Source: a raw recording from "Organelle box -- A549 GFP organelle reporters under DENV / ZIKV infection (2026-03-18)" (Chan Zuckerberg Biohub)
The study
Live A549 human lung adenocarcinoma cells, each well carrying one GFP-tagged organelle marker, were imaged in 3D every 6 hours on a spinning-disk confocal, either uninfected or after Dengue or Zika virus was added. The collection allows one organelle to be compared across these conditions.

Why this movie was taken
It is one of 8 Dengue fields (well C3) for this marker, alongside 8 Zika fields (D3) and 5 uninfected fields (B3); fields of one well may overlap and are not independent replicates. It was not chosen for what it shows. Left: GFP-tagged VPS35, a marker for retromer / endosomes, as a maximum projection that may not span the cells' whole depth, with gamma 0.7 and fixed contrast; the brightest parts can saturate. Right: label-free phase, one plane. Four frames at 0, 6, 12 and 18 h after the first frame; filming began a few hours after virus was added, dose not given. 0.353 µm per pixel. No channel reports which cells are infected. Cells can move, divide or detach unseen between frames. Bleaching, drift and focus are uncorrected.

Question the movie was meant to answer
What happens to the VPS35 signal and to the cells' number, shape and position over 18 h in a Dengue-exposed well, and does it differ from the other conditions?

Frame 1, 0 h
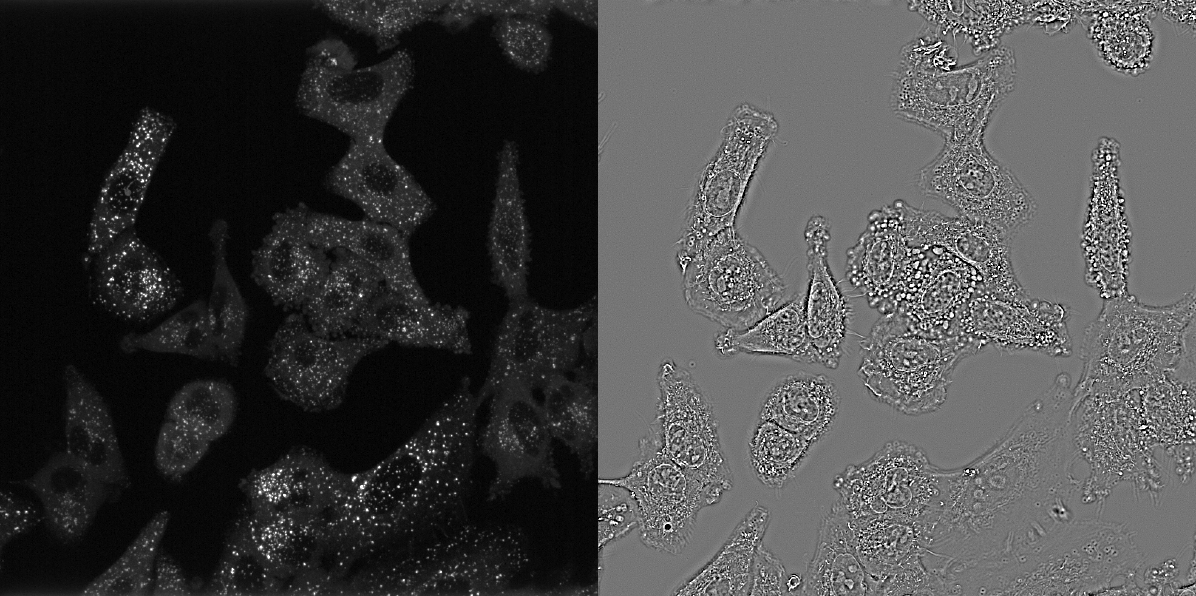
These A549 cells carry GFP on VPS35, the core of retromer, a coat complex that cycles between cytosol and endosome. In other work, Rab7 and SNX3 recruit it to endosomal membrane, where it helps sort receptors back to the Golgi or plasma membrane before they reach lysosomes. Dengue virus generally enters by endocytosis, fuses from acidified endosomes and then replicates on remodelled ER, so the experiment asks whether endosomal sorting compartments change as infection proceeds.

Both retromer pools are present now: discrete puncta mark endosomes, while a fainter haze that largely spares the nuclei is probably unbound cytosolic complex. Endosomes are scattered throughout some cells and gathered beside the nucleus in others, as in the lower cell of the bright pair, probably near the microtubule-organizing centre. Neighbours differ strongly in brightness, which could reflect expression, cell thickness or endosome load and cannot identify infection.

The cells are subconfluent, in small islands, and mostly spread, with intact nuclei. Some in the central island have beaded, bleb-like margins and many round phase-contrasted bodies. That suggests stress, but handling, crowding or early infection could each explain it. With virus added hours earlier, this frame is not a pre-infection baseline.

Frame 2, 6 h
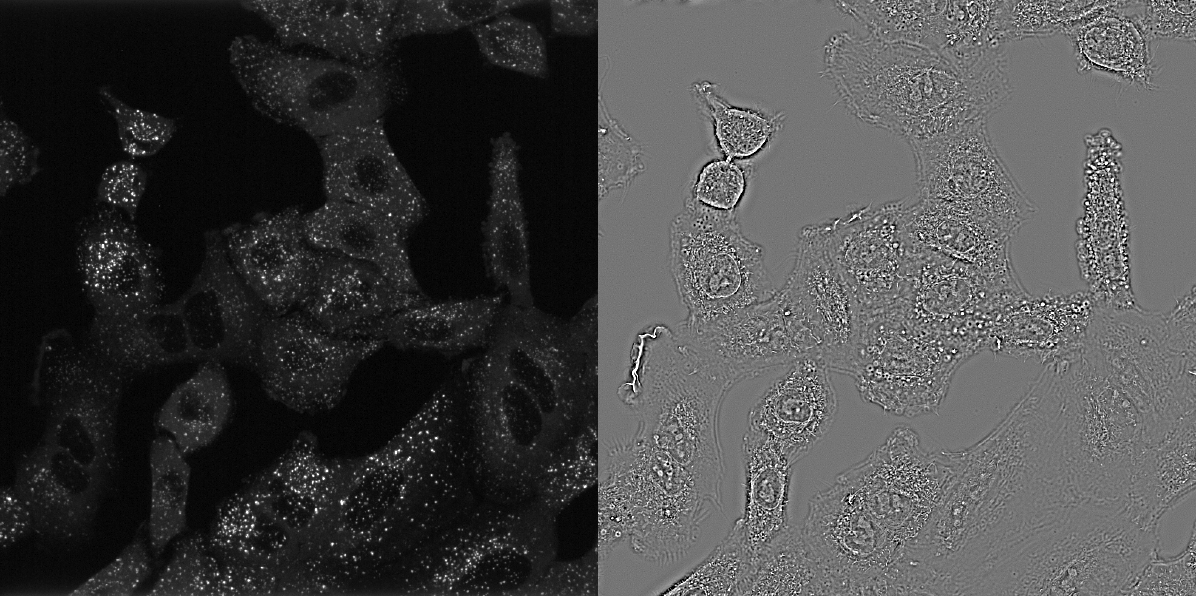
The cells have mostly spread and closed gaps, as growing, motile A549 cells do, with no sign yet of virus-driven cell loss. The central island has flattened and lost most of its blebs and round bodies, weakening my earlier stress reading, although the spindle-shaped cell beside it remains beaded. The dim triangular pair has spread to bridge the island and its neighbours. The compact doublet has become two elongated cells with a clear cleft, perhaps recent daughters separating.

Where the elongated upper cell of the bright pair lay, two small, punctate cells now touch at a narrow waist. They are probably its daughters after an unseen division, though retraction or migration could also explain them.

Retromer remains on discrete endosomes, still clustered beside nuclei in the brightest cells. The dim pair's haze has faded as it spread, plausibly because thinner cytoplasm puts less cytosolic VPS35 in the light path, so this need not mean protein loss. Nothing here singles out Dengue.

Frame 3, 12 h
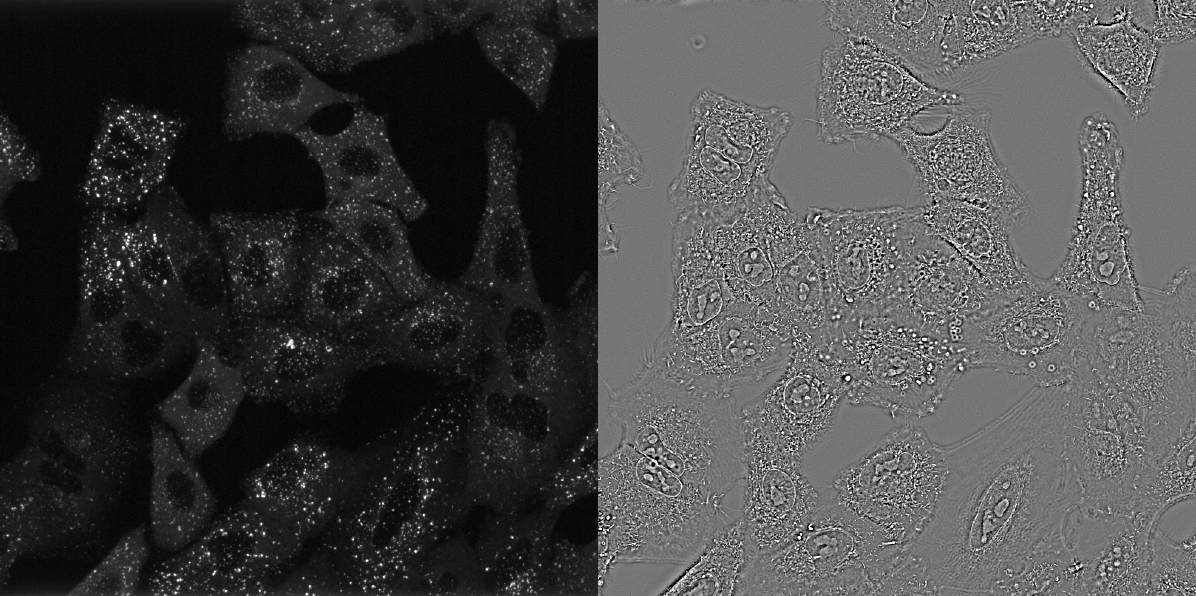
The island is still consolidating, with little sign of cell loss. The two small cells I took for daughters have become one broad, flat cell body with two nested nuclei and no visible border between them. That body covers about 1,140 µm², against 670 µm² for the pair at 6 h, and holds no less VPS35 signal than both did, so neither daughter seems to have left. Probably their division failed at the last step and left a binucleate cell, but two flattened cells with a hidden border would look alike. The lower bright neighbour, which had one nucleus, has given way to two puncta-rich cells, most simply its own daughters after an unseen division.

The dim pair's nuclei have moved apart. The beaded spindle-shaped cells have broadened, further weakening the stress reading. Spreading is not universal: the large upper cell has narrowed, and a gap has opened where it met its neighbour, probably through contraction or migration.

Retromer stays punctate. In the binucleate body its endosomes spread to the margins, whereas one lower island cell has gained a very bright cluster beside its nucleus. Clustered or enlarged endosomes, or a local overlap in projection, could produce that; one cell cannot implicate Dengue.

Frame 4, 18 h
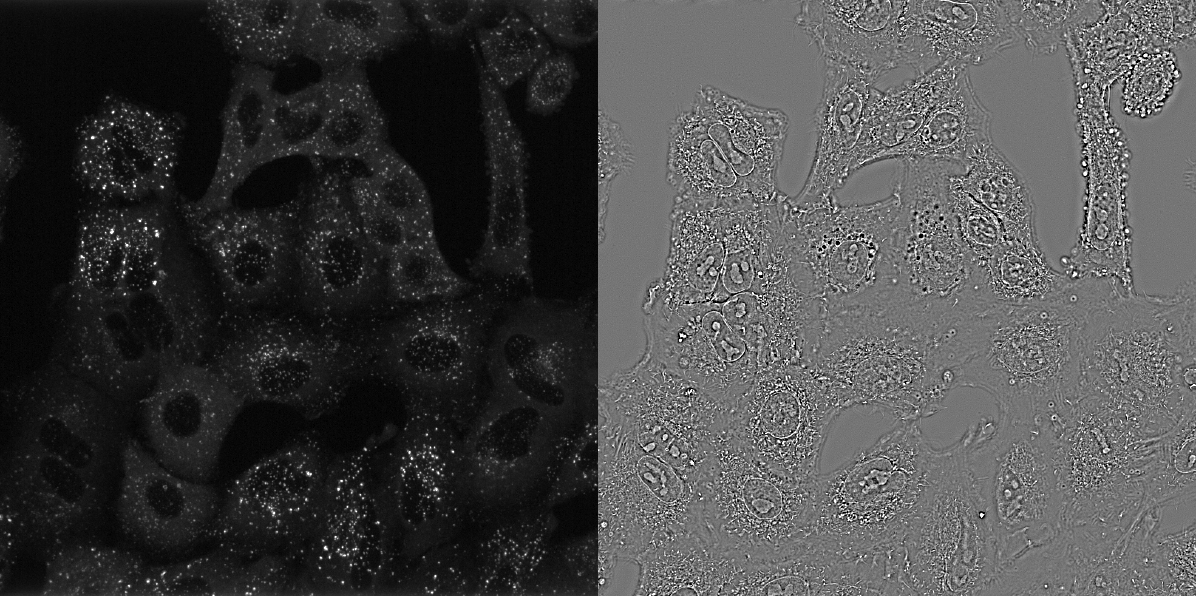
The cells are still multiplying and closing ranks, so Dengue exposure has not visibly stopped growth here. Along the bridge where three nuclei lay there are now six. The three nearest the island are the smaller ones, and two of them face each other across a sharp cleft, as fresh daughters would; unseen divisions are the simplest source, although cells moving in from the sheet above could supply some of the others. The broad flat cell below the island has likewise given way to two narrower, brightly punctate cells, plausibly its daughters. The binucleate cell keeps both its nuclei.

Not every cell is spreading. The tall, beaded-edged cell has drawn in its broad foot while lengthening by at least 10 µm to touch the cells above it, which fits migration or stretching between contacts better than collapse. A rounded, beaded cell sits beside its upper end; retraction, stress or recent division could explain that one. In two island cells the fine dark bodies that ringed the nuclei in phase at 12 h are now larger and more distinct, possibly lipid droplets or vacuoles, though focus could affect their contrast.

Retromer remains endosomal. The very bright juxtanuclear cluster has resolved into ordinary puncta around the nucleus, so it was transient rather than the start of progressive aggregation. Without infected-cell labelling, nothing here can be assigned to Dengue.

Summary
Retromer containing VPS35 cycles between cytosol and endosomes, where it retrieves receptors before they reach lysosomes. Throughout these A549 cells it labels discrete endosomes over a fainter, probably cytosolic haze.

At 0 h the cells form small islands, some with blebbed or beaded margins. By 6 h the central island has flattened and lost most of its blebs, neighbours have bridged gaps, and two small cells touch at a waist, probably recent daughters. By 12 h those two have become one flat body with two nuclei, probably after a failed division, while the bright cell below has become two; one lower island cell holds a very bright juxtanuclear VPS35 cluster. By 18 h that cluster has given way to ordinary puncta, and nuclei have multiplied along the upper bridge and below the island, most simply through unseen divisions. The tall beaded cell has lengthened to touch the cells above it. The sheet still has holes.

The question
For this field: cells become more numerous, flatten and close gaps, covering 48, 61, 68 and 74% of the view at 0, 6, 12 and 18 h, without mass rounding or loss, though unseen detachment cannot be excluded. VPS35 stays punctate, and I see no progressive aggregation. Brighter puncta do thin out, from about 45 to 29 per 1,000 µm² of cell, while total VPS35 signal rises only about 7%. A uniform 30% dimming would produce nearly the same fall, so dilution as cells flatten, lower expression or bleaching cannot be told from loss of retromer from endosomes.

Partial comparison: the same puncta count fell from 49 to 35 and 54 to 43 in two other Dengue fields and from 50 to 40 in one Zika field, but held at 58 to 55 and 53 to 55 in two uninfected fields. Total signal rose 7–16% in the virus-exposed fields and 31–39% in the uninfected ones. Coverage reached 63–76% in Dengue, 85% in Zika and 85–87% in uninfected fields. The virus-exposed wells therefore gained less VPS35 signal, in a pattern not unique to Dengue. With one well per condition, different starting densities and brightness, no usable 6 h uninfected frame and infected cells unmarked, this is a lead, not an infection effect. Cell shape offers no clear marker: uninfected cells also show beaded margins at 0 h. One other Dengue field contains shrunken, heavily blebbed bodies at 18 h, probably dying cells, too few to assign to virus.

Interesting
1. In two island cells, fine dark bodies around the nuclei in phase at 12 h are larger and more distinct at 18 h. They could be lipid droplets or vacuoles; focus could also change their contrast. Similar bodies occur in an uninfected field at 18 h, so they are not specific to Dengue. Other work disagrees on direction, reporting more droplets after Dengue infection (PMC2760139) or their consumption by autophagy (PMC3185800). Low confidence in identity. Test with BODIPY, LysoTracker and viral NS3 staining, using focal stacks and counts in uninfected wells.

2. The upper bright cell probably became binucleate: two cells joined by a thin neck at 6 h are one body with two nested nuclei at 12 and 18 h, with VPS35 signal close to the original single cell's. Late cytokinesis failure fits; two tightly joined cells with a hidden border remain possible. Moderate confidence. The paired nuclei in the dim flat area near the edge are a weaker case, since two separate cells lay there at 0 h. Test with membrane and DNA labels filmed every few minutes, comparing frequency in uninfected cells.

3. The two bright, puncta-rich cells and their apparent descendants stay bright while the flat cells beside them stay dim. Heritable reporter expression could explain this; thickness or endosome load could too. Moderate confidence in the pattern, low in the cause. Test by lineage tracking, and by staining total VPS35 and an endosome marker in the same cells.

